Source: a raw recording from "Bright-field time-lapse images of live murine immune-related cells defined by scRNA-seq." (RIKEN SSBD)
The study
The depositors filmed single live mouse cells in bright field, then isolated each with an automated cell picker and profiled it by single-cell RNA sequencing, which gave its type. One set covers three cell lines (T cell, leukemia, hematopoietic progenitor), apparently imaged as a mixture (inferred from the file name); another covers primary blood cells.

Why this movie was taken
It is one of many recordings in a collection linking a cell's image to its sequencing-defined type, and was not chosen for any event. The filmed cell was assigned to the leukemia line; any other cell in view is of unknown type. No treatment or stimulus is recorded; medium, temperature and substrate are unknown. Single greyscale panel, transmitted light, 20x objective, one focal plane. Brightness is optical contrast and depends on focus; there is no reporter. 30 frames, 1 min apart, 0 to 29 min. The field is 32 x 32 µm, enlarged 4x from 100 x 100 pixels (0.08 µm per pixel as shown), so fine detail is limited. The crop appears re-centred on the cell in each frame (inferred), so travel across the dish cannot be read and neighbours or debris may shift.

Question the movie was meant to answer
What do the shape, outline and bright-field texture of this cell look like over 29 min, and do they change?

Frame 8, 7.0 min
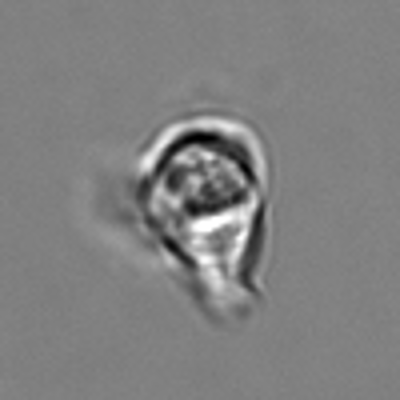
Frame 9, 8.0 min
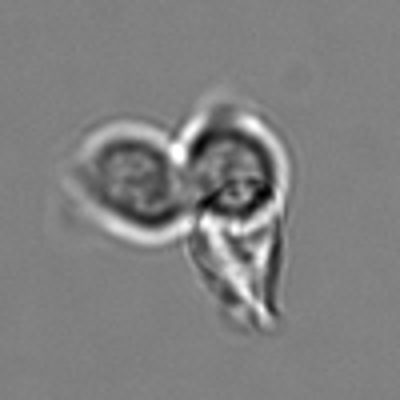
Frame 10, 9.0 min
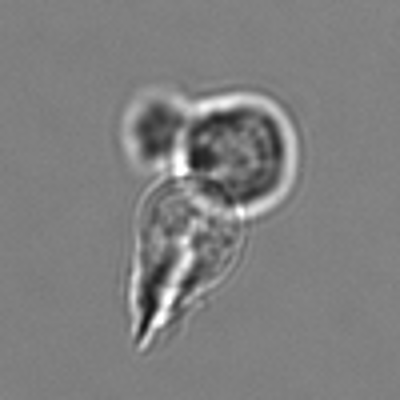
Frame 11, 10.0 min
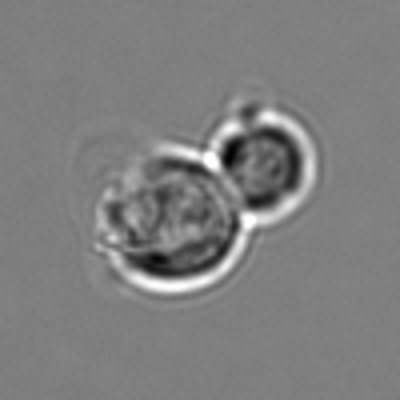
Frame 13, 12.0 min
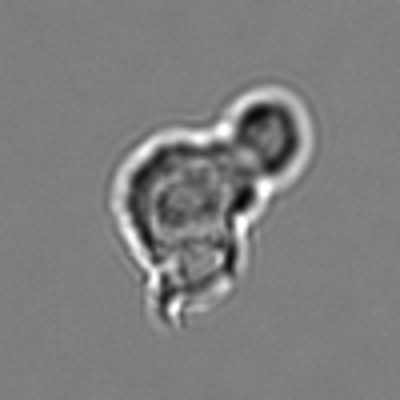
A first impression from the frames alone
The cell may choose between two fronts twice, each time reducing the loser to a dark-cored knob beside the rear. Seen: at 8 min three parts meet, a rounded side body with a faint sheet beyond it, a second round body, and a ridged tail. At 9 min a blurred lobe about 4 µm wide lies on the same side as the 8 min side body. At 10 min only a knob of about 2 µm remains on the round body, and by 11 min it is gone. At 19 min two arms diverge from one rear. At 20 min a dark-cored knob of 3-4 µm sits beside the rear where the blunt arm lay, is smaller at 21 min, faint at 22 min and gone at 23 min. Earlier notes treated the second episode as a choice between fronts and left the 8 min side body unmatched. Read together, the two series look alike: an arm becomes a shrinking knob at the rear over 2-3 min while the other front advances (about 13 µm in the minute to 10 min, about 8 µm in the minute to 20 min). Established: migrating leukocytes retract losing protrusions, and in dendritic cells RhoA-driven contraction does this (PMC7265309). Inference: losers may be cleared into the rear by a repeatable route. The link between 8, 9 and 10 min rests on position at one frame per minute.

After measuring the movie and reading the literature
One arm withdrawn; claimed earlier repeat fails
In one of two claimed events, a crawling mouse leukemia cell probably drew one of its two arms back toward a small knob at its rear, but in the other, re-aligning the frames shows the cell moving into the lobe that was said to lose.

Two tests went against the finding. Lobe identity failed in one of the two claimed episodes, and none of five other movies showed the sequence. Continuity, volume and mechanism could not be tested with one bright-field frame per minute.

The shapes are real. At 8 min three parts meet, at 9 min a blurred lobe adjoins the round body, and at 10 min a nub is there; the dark core falls from 11.0 to 1.7 um2. At 19 min two arms diverge; a knob beside the rear then falls from 7.5 to 2.9 um2 between 20 and 21 min and is not separable at 22 min.

Each frame is re-centred, which can make different parts look like one lobe. The faint fixed background allowed registration. The shift from 8 to 9 min scored z 6.2, against a maximum of 4.4 in 40 mismatched pairs, and closes with longer intervals. The cell moved about 10 um toward the supposed loser. At 9 min it covered 95% of the side body's former site and none of the former round body's or tail's. The 9 min round body lies 2.6 um from that site, the lobe 7 um away. So the side body was probably where the cell went. The lobe may still be some smaller branch; its link to the 10 min nub rests on a shift without closure.

The second episode stands better. The 19 to 20 min shift closes in two ways. The cell moved about 11 um toward the right arm, 96% of whose site stayed covered, while the other arm's base was left. The knob stays with the rear as it shrinks. Against this, only 24% of the blunt arm's former site remained in view, so a piece or a second cell left outside is not excluded, and the knob is 14 um from the old arm tip. That it is the arm's remnant, and that contraction drew it in, are inferences. By eye, a small knob at a far tip at 17 min and a stable dark rear lobe in another leukemia cell show that such looks are not specific.

Only one of the five other cells crawled comparably, so their silence is weak.

The record reports no behaviour and no paper was found. Withdrawal of losing fronts is established in neutrophil-like cells (PMC10150694) and dendritic cells (PMC7265309). What remains is one probable, ordinary arm withdrawal in one cell; a repeatable clearing route is not supported.

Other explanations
(1) The 8 min side body shrank into the 9 min lobe, as claimed: about 10-15%. For: same side in crop coordinates; the lobe's core does shrink from 11.0 to 1.7 um2. Against: registered positions and coverage. It survives only if the whole cell, lobe included, moved. (2) The 9 min lobe is a new or residual protrusion beyond the side body: about 55%; fits its place on the travel side; its own fate, including shrinking as a minor losing branch, is untested because 9->10 lacks closure. (3) The knobs are blebs or bulges unrelated to arms: about 30% for 20 min. For: by eye, a similar small knob sits at a far tip at 17 min. (4) A second cell, or a piece left behind, at 15-20 min: about 15-20%. For: bright lines separate the left body at 16-18 min; outline area is 276-331 um2 at 15-19 min and about 214-254 before and after, as spreading or an added cell would both give; the arm's site mostly leaves view. Against: arms look continuous at 19 min, the in-view part is empty. (5) Optical effect: dark centres also appear by eye in a stable rear lobe in plate8_27, so a dark core does not mark a collapsing arm; thresholding did not isolate that lobe cleanly, so this is by eye only.

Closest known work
Nearest: PMC10150694 (opened, passages read): HL-60 neutrophil-like cells with split fronts; the loser retracts, in many cells fully to the obstacle apex before any reversal, and myosin accumulates at the losing front after the decision. Same: competing fronts, loser withdrawn. Different: bifurcating channels, human cells, reporters, seconds-scale sampling; no shrinking knob by the rear in the passages read. PMC7265309 (opened, passages read): dendritic cells retract lateral protrusions via microtubule loss, Lfc/RhoA and actomyosin. Same: losing arms withdrawn. Different: pillars/channels, mechanism tested; no knob in the passages read. Not opened, search openings only: PMC12088397 (pseudopod competition model), PMC9763939 (amoeboid B-cell leukemic lines), PMC5614560 (HL-60 pseudopods in 3D). Left as new: at most a knob-shaped remnant by the rear, 1 event in 1 cell, unproven.

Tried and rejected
Crop-coordinate matching of lobes: rejected, as the crop shifts 10-13 um per minute here. First registration, less filtered: gave (0,32) for 8->9 and (-3,-26) for 9->10; rejected for 8->9 because high-passed data gave another peak that closes; for 9->10 the high-passed peak is preferred without closure. Global least-squares track: broken by weak links, its montage is not used. Attempts to close 9->10: no peak above null. Outline area as a one-cell test: inconclusive. My first claim that the whole blunt-arm site was seen empty: withdrawn, since only 24% of it stays in view. Several windowed core sizes in a check touched the window and are unused; the plate8_27 control coordinate missed.
Could processing cause it? Yes for the link in episode 1: re-centred cropping makes a moving cell's parts appear to keep their side. 4x enlargement and single-plane focus limit knob size and darkness. No frames were dropped or averaged, but 1 min sampling can join unrelated bulges into a series.

